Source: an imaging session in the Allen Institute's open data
# A thin band rich in fast cells leads a column of mouse visual cortex

About 200 µm below the surface of this mouse's primary visual cortex lies a sheet of neurons that behaves unlike the cells just above it. It dominates the first response when a pattern appears. A minority of its cells favour motion so fast that most of the column falls quiet. And when a pattern sets the resting column beating four to five times a second, this sheet is about 11 ms ahead of the beat. One imaging plane higher, these properties have almost gone.

The column also depends heavily on the state of the animal. Running largely stops the beat, excites the deepest cells and quiets many superficial ones. Late in the hour, most of the visual signal disappears whenever the mouse rests for long, and returns in full when it runs.

## The circuit and the experiment

Primary visual cortex receives the eye's signals through the thalamus. In the textbook scheme, thalamic axons end most densely in layer 4, which drives layers 2 and 3 above it. These in turn drive layer 5 below, a main output of the cortex. Layer 1, at the surface, holds a sparse population of inhibitory cells. Inhibition within each layer limits how many neurons can fire together, and arousal adjusts the whole circuit.

The mouse, a five-month-old male, made a calcium indicator in excitatory and inhibitory neurons alike, concentrated in their cell bodies. A two-photon microscope followed 3,627 neurons in eight stacked planes, each 400 µm square, at nominal depths of 47 to 317 µm. Each plane was sampled 10.7 times a second. Activity is given as ΔF/F, the percentage rise in a cell's fluorescence over its baseline, which is an indirect measure of firing.

The mouse had no task. For about an hour it watched striped gratings drift in eight directions, each shown for two seconds with one second of grey between, and occasional blank trials. Four 14-minute blocks alternated between varying the contrast (5 to 80%) and varying the drift rate (1 to 15 Hz, or stripes passing a point per second). Six minutes of grey separated the two halves. The mouse ran on a disc for 17% of the time. Gratings appeared one second earlier than logged, and times run from their appearance. Tuning and running effects come from the first three blocks unless stated otherwise.

The activity of 96% of cells depended on which grating was shown, and 38% were clearly driven above their grey-screen level by their best grating. In the first half of the session, the population identified the direction of virtually all 546 gratings in held-out trials, even at 5% contrast.

## Fast motion is carried by a narrow band

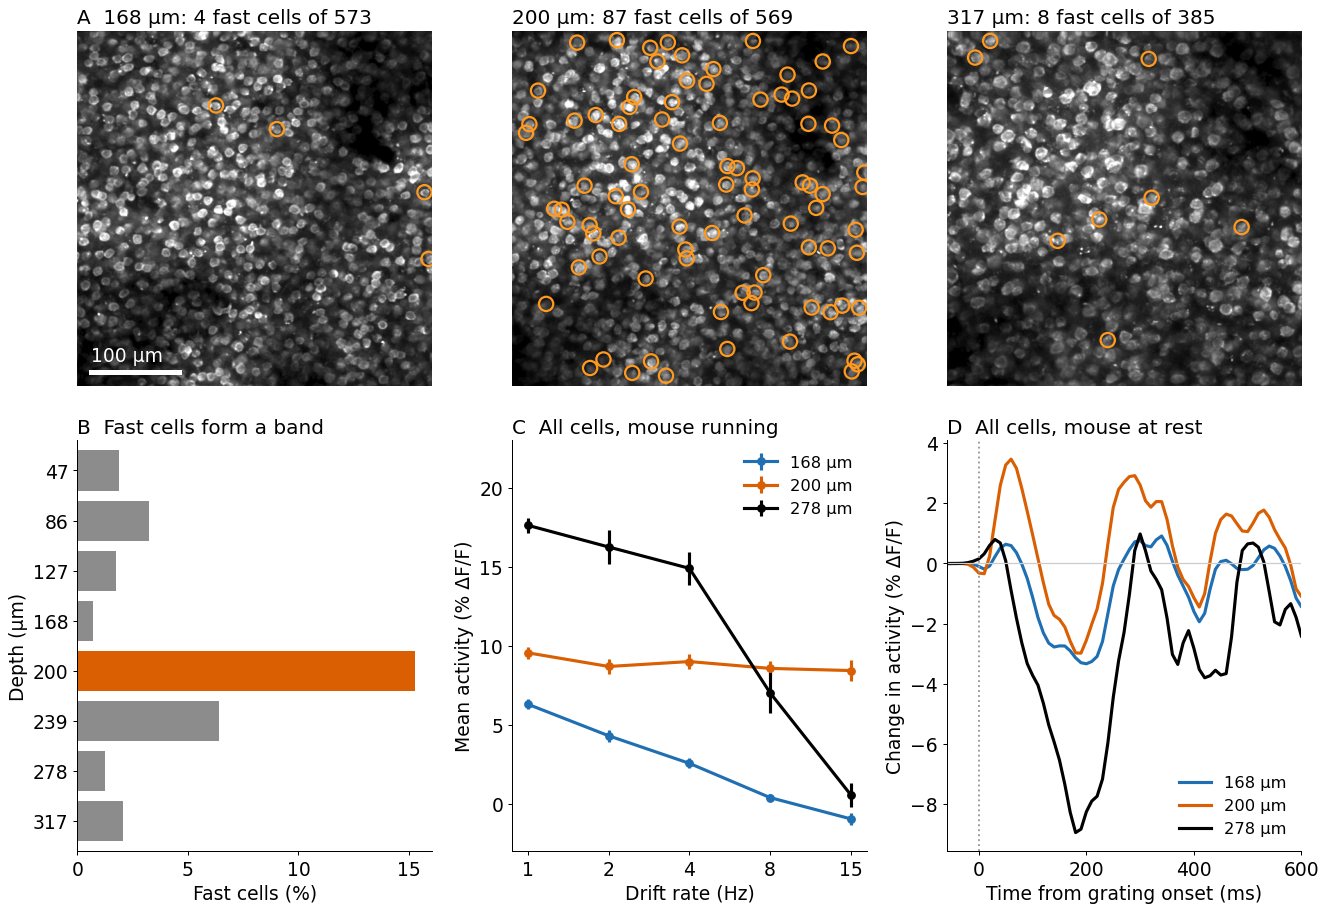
*A, Three planes, with fast cells circled. B, Their share at each depth. C, Mean activity against drift rate. D, The first 600 ms of the response at rest. The small early rise at 278 µm continues a climb that preceded the grating.*

Most cells preferred slow motion. A minority, here called fast cells, were more active at 8–15 Hz than at 1–2 Hz or on a grey screen. They made up 15% of the cells at 200 µm and 6% at 239 µm, but only 0.7% at 168 µm and 1.2% at 278 µm. Two planes thus held 127 of the 168 fast cells. Within the band they were scattered among slower neighbours.

Across all running trials, raising the drift rate from 1 to 15 Hz cut mean activity at 278 µm from 17.6% to 0.6%, and at 168 µm from 6.3% to about zero. At 200 µm it barely changed, from 9.6% to 8.4%. That flat average hides a handover: the fast cells rose from 5% to 44% while their neighbours fell from 10% to 2%.

The band was also the most responsive plane, with 67% of its cells clearly driven against 32% at 168 µm. That alone does not explain its taste for speed. Among driven cells only, 38% at 200 µm and 35% at 239 µm did best at 8 or 15 Hz, against 13% and 10% in the flanking planes. The band appeared among both dim and bright cells, and it survived full subtraction of the glow from surrounding tissue. About half an hour later, in 22 running trials, 85% of the fast cells at 200 µm again preferred fast motion. Only 5 of the 27 fast cells above the band did so, which makes those few doubtful.

Other work shows that mouse thalamic neurons prefer faster drift than cortical neurons do (Camillo and colleagues, 2020), and that responsiveness rises from layer 2 towards layer 4 (O'Herron and colleagues, 2020). The probable explanation is that the band receives strong, direct thalamic input whose fastest part is poorly passed on. The surprise is its sharp upper edge, between planes nominally 32 µm apart.

My guess is that the band is the top of layer 4, although 200 µm is shallow for that layer. Cell bodies were smallest and most numerous at 239 µm, at about 10 µm across. At 317 µm they were sparser and about 12.6 µm across, as expected of layer 5. No anatomical marker confirms these assignments.

## The band dominates the first volley, then the column pauses

Within 90 ms of the onset of a strong grating, 30% of the cells at 200 µm had increased their activity. The figure was 11% at 239 µm, 6–9% deeper down, 7% at 168 µm and 2–3% at 86 and 127 µm. Among the band's fast cells it was 72%. The planes at 168 and 200 µm were scanned at the same instant, so scanning order cannot account for their difference. The band stood out more in numbers than in timing, since early cells elsewhere rose only about 4–12 ms later.

In the resting mouse, this first volley peaked at roughly 60 ms and was followed by a pause at every depth. Activity fell below its starting level in 83% of cells, reached a trough at 160–200 ms, and rebounded at about 300 ms. The trough was deepest at 278 µm. During running, 1 Hz gratings produced no such pause, but fast gratings still cut activity outside the band.

This sequence fits a thalamic volley that recruits inhibition, in the cortex or the thalamus, and briefly cuts off further excitation. That input may extend below the band. Cells whose activity rose and fell strongly with each passing stripe, another trait of neurons close to the thalamic input, made up 36–38% of well-driven cells at 200, 239 and 278 µm alike, against 11% at 127 µm.

## At rest the column beats, and the stimulus shifts the tempo

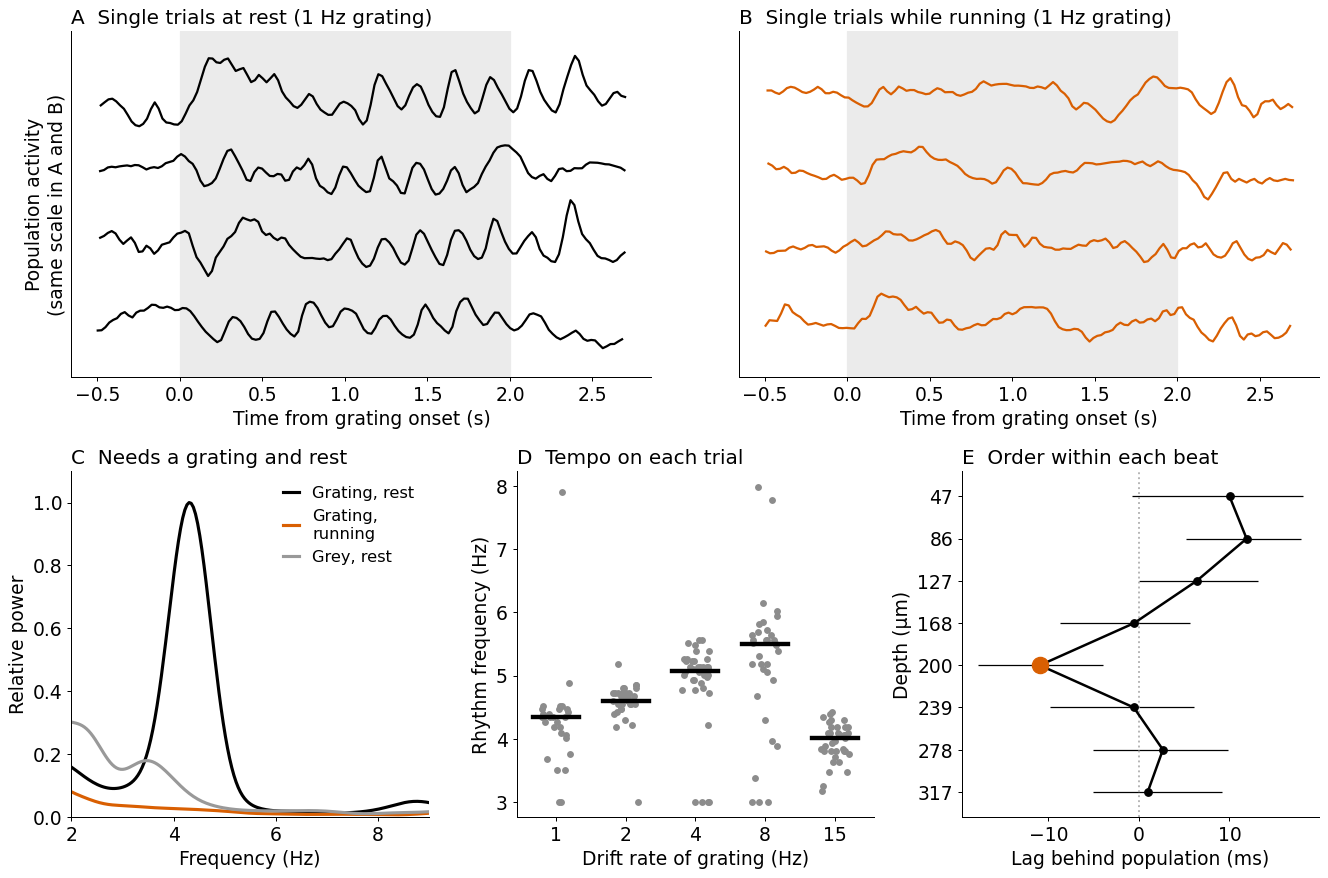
*A and B, Typical single trials, with the grating period shaded. C, Strength of fluctuations at each frequency. D, Tempo on individual resting trials, with medians. E, Median lag of cells at each depth, with bars spanning the middle half.*

The rebound was the first beat of a rhythm that often lasted as long as the grating. In the first half of the session, gratings of 20% contrast or more produced a clear rhythm on 77% of resting trials and 18% of running trials. It appeared in 12% of comparable stretches of rest on grey. Its median power was 22 times greater at rest than during running. It was weak at 5 and 10% contrast.

Most of the column took part. In all, 84% of cells were locked to the rhythm measured in other planes, and about 72% remained locked after full subtraction of surrounding glow. Virtually all peaked within a quarter cycle of the rest, with no group firing in opposition.

The rhythm did not copy the stripes, yet its tempo depended on them. Gratings drifting at 1, 2, 4 and 8 Hz produced rhythms of about 4.35, 4.6, 5.1 and 5.5 Hz, the last of them weak. At 15 Hz the rhythm was strong again and dropped to 4.0 Hz. The same rise and fall appeared in both halves of the block. Because the planes were scanned in a staggered order, together they resolve frequencies that a single plane could not.

Each beat had an order. Cells at 200 µm peaked 11 ms ahead of the population, and those at 168 and 239 µm were about level with it. Cells at 127 µm lagged by 6 ms and those at 86 µm by 12 ms, while the two deepest planes lagged by 1–3 ms. Activity thus appeared to spread outward from the band, taking about 23 ms to reach the top of layer 2. The order held among cells whose calcium signals decayed at similar rates. This order and the stimulus-dependent tempo are both hard to explain by breathing or brain movement.

Visually evoked rhythms of 3–5 Hz are known in mouse visual cortex (Einstein and colleagues, 2017), and have been tied to the loop between thalamus and cortex (Nestvogel and McCormick, 2022). They also grow with stimulus familiarity (Gao and colleagues, 2021), which this session cannot test. Other work found them stronger at rest too, though still present in aroused or moving mice.

The lead of the band suggests that each beat enters from the thalamus. I would guess that stronger input shortens the pause between beats, and that 15 Hz is too fast to drive much of the thalamus. Against that guess, the band itself was no less active at 15 Hz.

## At rest, gratings lower the column's mean activity

In the resting mouse, a grating mostly moved activity from many cells to a few. Mean activity was 6.7% during the long grey period, and 5.5%, 3.0% and 4.6% during high-contrast gratings at 1, 8 and 15 Hz. During running only faster gratings lowered it: 1 Hz gratings raised it from about 8% to 9%.

At rest, averaged over directions, 1 Hz gratings raised the activity of 15% of cells and lowered that of 29%. At 8 Hz, only 4% were raised and 53% were lowered. The 53 cells in layer 1 were among the most affected, with 74% lowered. This was not a peculiarity of the long grey period: compared with the faintest gratings, 8 Hz gratings lowered 55% of all cells.

Broad inhibition is one possible mechanism, although inhibitory neurons carried the indicator too, and 8 Hz gratings raised few cells outside the band. A withdrawal of background excitation could look the same, and the recording cannot tell the two apart.

## Running has opposite effects at different depths

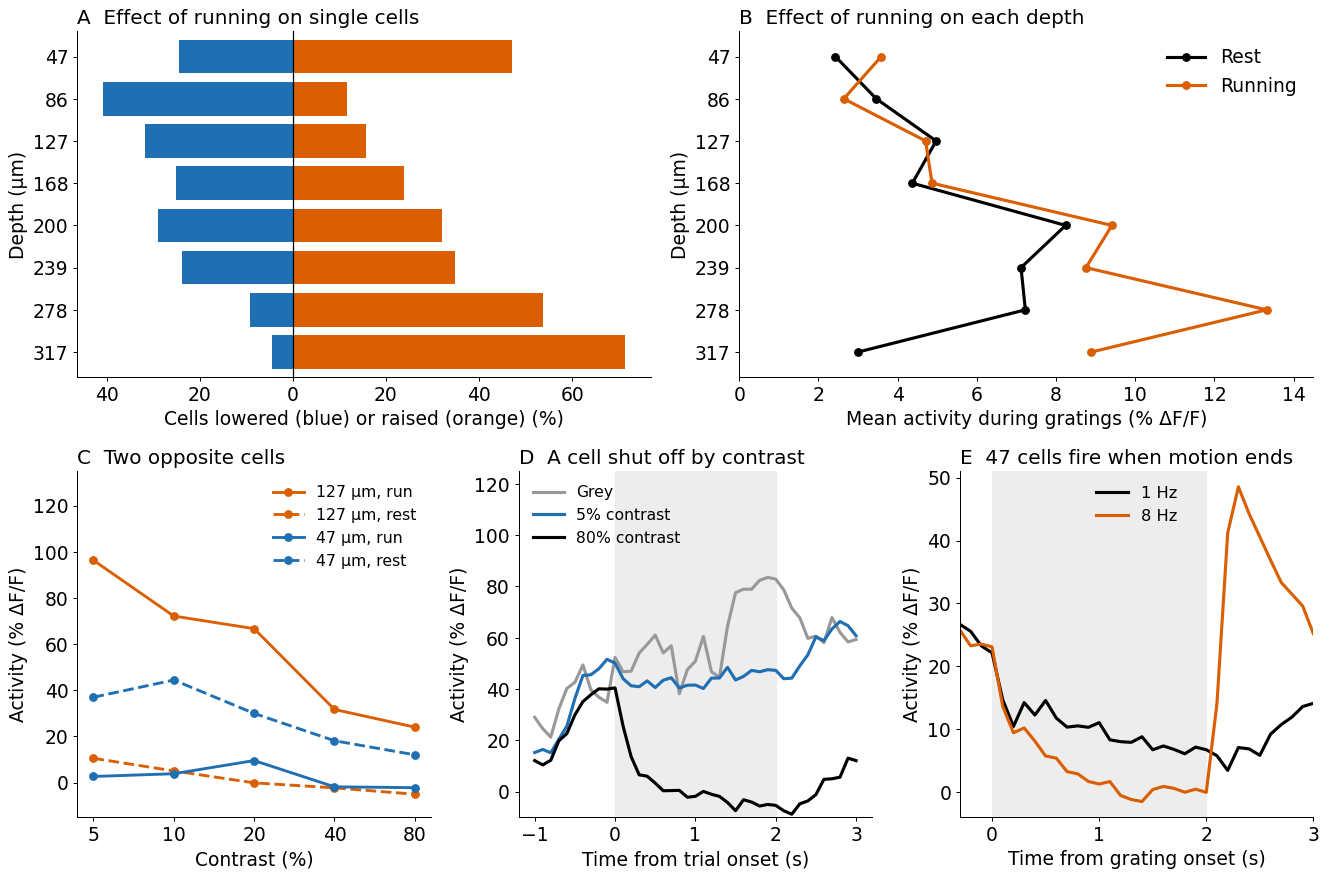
*A, Share of cells lowered or raised by running. B, Mean activity at each depth. C to E, Unusual cells, described in the next section. Shading marks the stimulus period.*

For the same stimuli, running raised the activity of 34% of cells and lowered that of 24%. The balance changed steadily with depth. At 86 µm, 12% of cells were raised and 41% lowered. At 200 µm the two groups were about equal. At 317 µm, 71% were raised and only 4% lowered, and mean activity went from 3.0% to 8.9%. Layer 1 broke the trend, with 47% raised and 25% lowered. The lowering came mainly with faint or fast gratings. With strong 1 Hz gratings, no plane lost activity on average.

Each cell's response to running was repeatable, correlating at 0.82 between the two contrast blocks. It also differed in kind between depths. Among cells well driven by 1 Hz gratings at 200 µm, running raised activity for the preferred direction from 43% to 60%, while activity for perpendicular motion stayed near 3%. At 317 µm it raised both, from 25% to 49% and from 3% to 13%. Deep cells thus also gained activity that did not depend on direction. They were likewise more active when the mouse ran on a grey screen, though it did so for only 24 seconds.

The gradient was present in raw fluorescence and after full subtraction of surrounding glow. Acetylcholine is a plausible cause of the deep increase, if those cells belong to layer 5. Its axons in visual cortex signal locomotion, and stimulating them enhances responses in layer 5 but not in layers 2 and 3 (Yogesh and Keller, 2024). Running and arousal cannot be separated here.

## Cells that prefer the absence of a pattern

By a strict criterion, 47 cells, 1.3% of the population, burst when a fast grating ended. On held-out trials they averaged 2% during an 8 Hz grating and 42% in the half second after it, about twice their level just before the grating. After a 1 Hz grating they reached only 6%, and on blank trials 12%. Eighteen lay at 278 µm, where fast motion caused the steepest fall in activity, and none was a fast cell. The strongest went from 5% to 132%. A rebound from strong inhibition is the likely cause.

One cell at 239 µm worked as an inverted contrast meter. Its activity was 62% on blank trials, then 44%, 25%, 9% and 1% as contrast doubled from 5 to 40%.

Two other cells were opposites with respect to running. On grey or faint gratings, a cell at 127 µm averaged 86% during running and 9% at rest, and fast gratings silenced it even during running. That resembles the inhibitory neurons expressing the peptide VIP, which favour locomotion and weak stimuli (Millman and colleagues, 2020), though its identity is unknown. Under the same faint stimuli, a layer 1 cell averaged 40% at rest and 2% during running. These single cells were picked as extremes and show the range of the circuit, not its typical behaviour.

## Late in the hour, the visual signal fades during rest

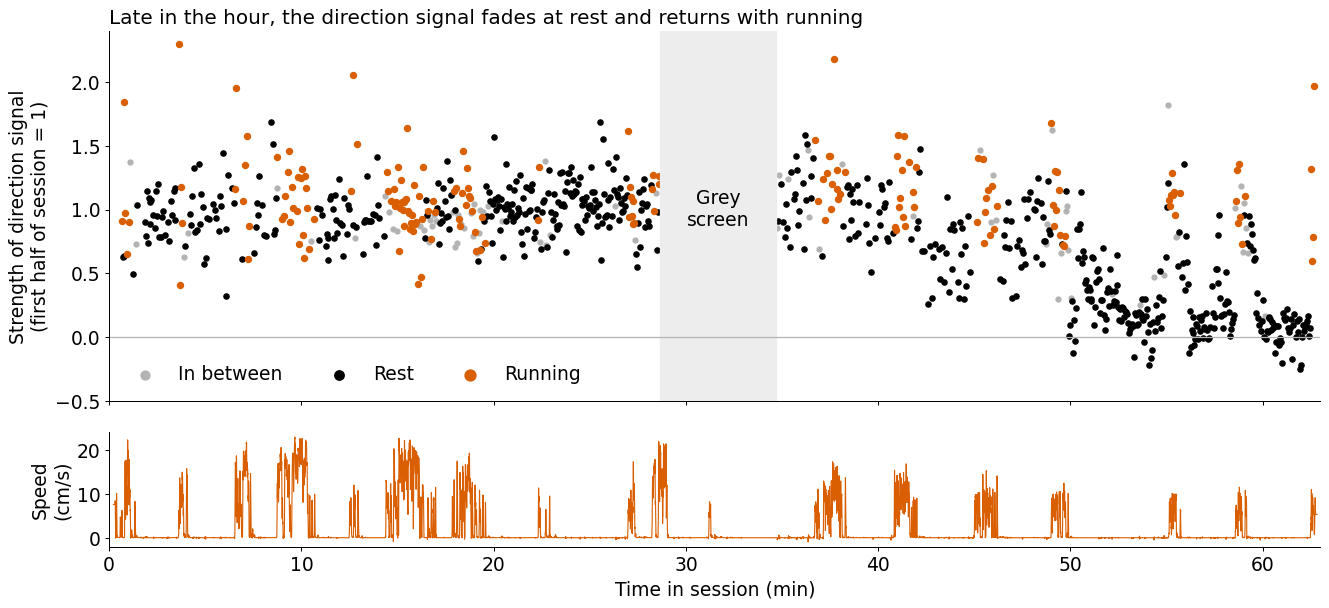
*Each dot is one grating of at least 20% contrast. Its height shows how strongly the population expressed its usual pattern for that direction. Running speed is below.*

On a scale where the first half of the session averages 1, the population's median direction signal in the first drift-rate block was 1.03 at rest and 1.02 during running. In the last block, with the same stimuli, it was 0.17 at rest and 1.07 during running. Every plane below layer 1 was affected, including the band. The rhythm faded too, from 69% of resting trials to 27%.

The loss developed after each bout of running. The signal stood at 0.72 in the first 15 seconds of rest, roughly 0.5 in the next 15 seconds and 0.15 thereafter. It came back with each of the last three bouts. Twice it returned from one trial to the next, and once it climbed for about 15 seconds before the mouse set off. Such complete recovery rules out bleaching or damage, and the focus drifted by less than 1 µm.

The cortex had not fallen silent. Its mean activity at rest was slightly higher than before, 6.1% against 4.9%, and slow shared fluctuations at 1–3 Hz had about three times the power. The cells that gained activity tended to be those that favoured a grey screen (correlation 0.67). Some visual information still arrived, since the population identified direction on 76% of these trials, where chance is 12.5%.

My guess is that the mouse grew drowsy. Drooping eyelids, a narrowed pupil or a less responsive thalamus could each weaken the input, and the loss within the band points to a cause at or before the entry to cortex. No eye recording was available to decide among them. The slow fluctuations tracked the loss only weakly from trial to trial, so they do not establish sleep. What the session does show is that stillness covered two very different conditions in one mouse: a rhythmic cortex that represented the screen accurately, and a cortex just as active that retained only a sixth of its usual direction signal.

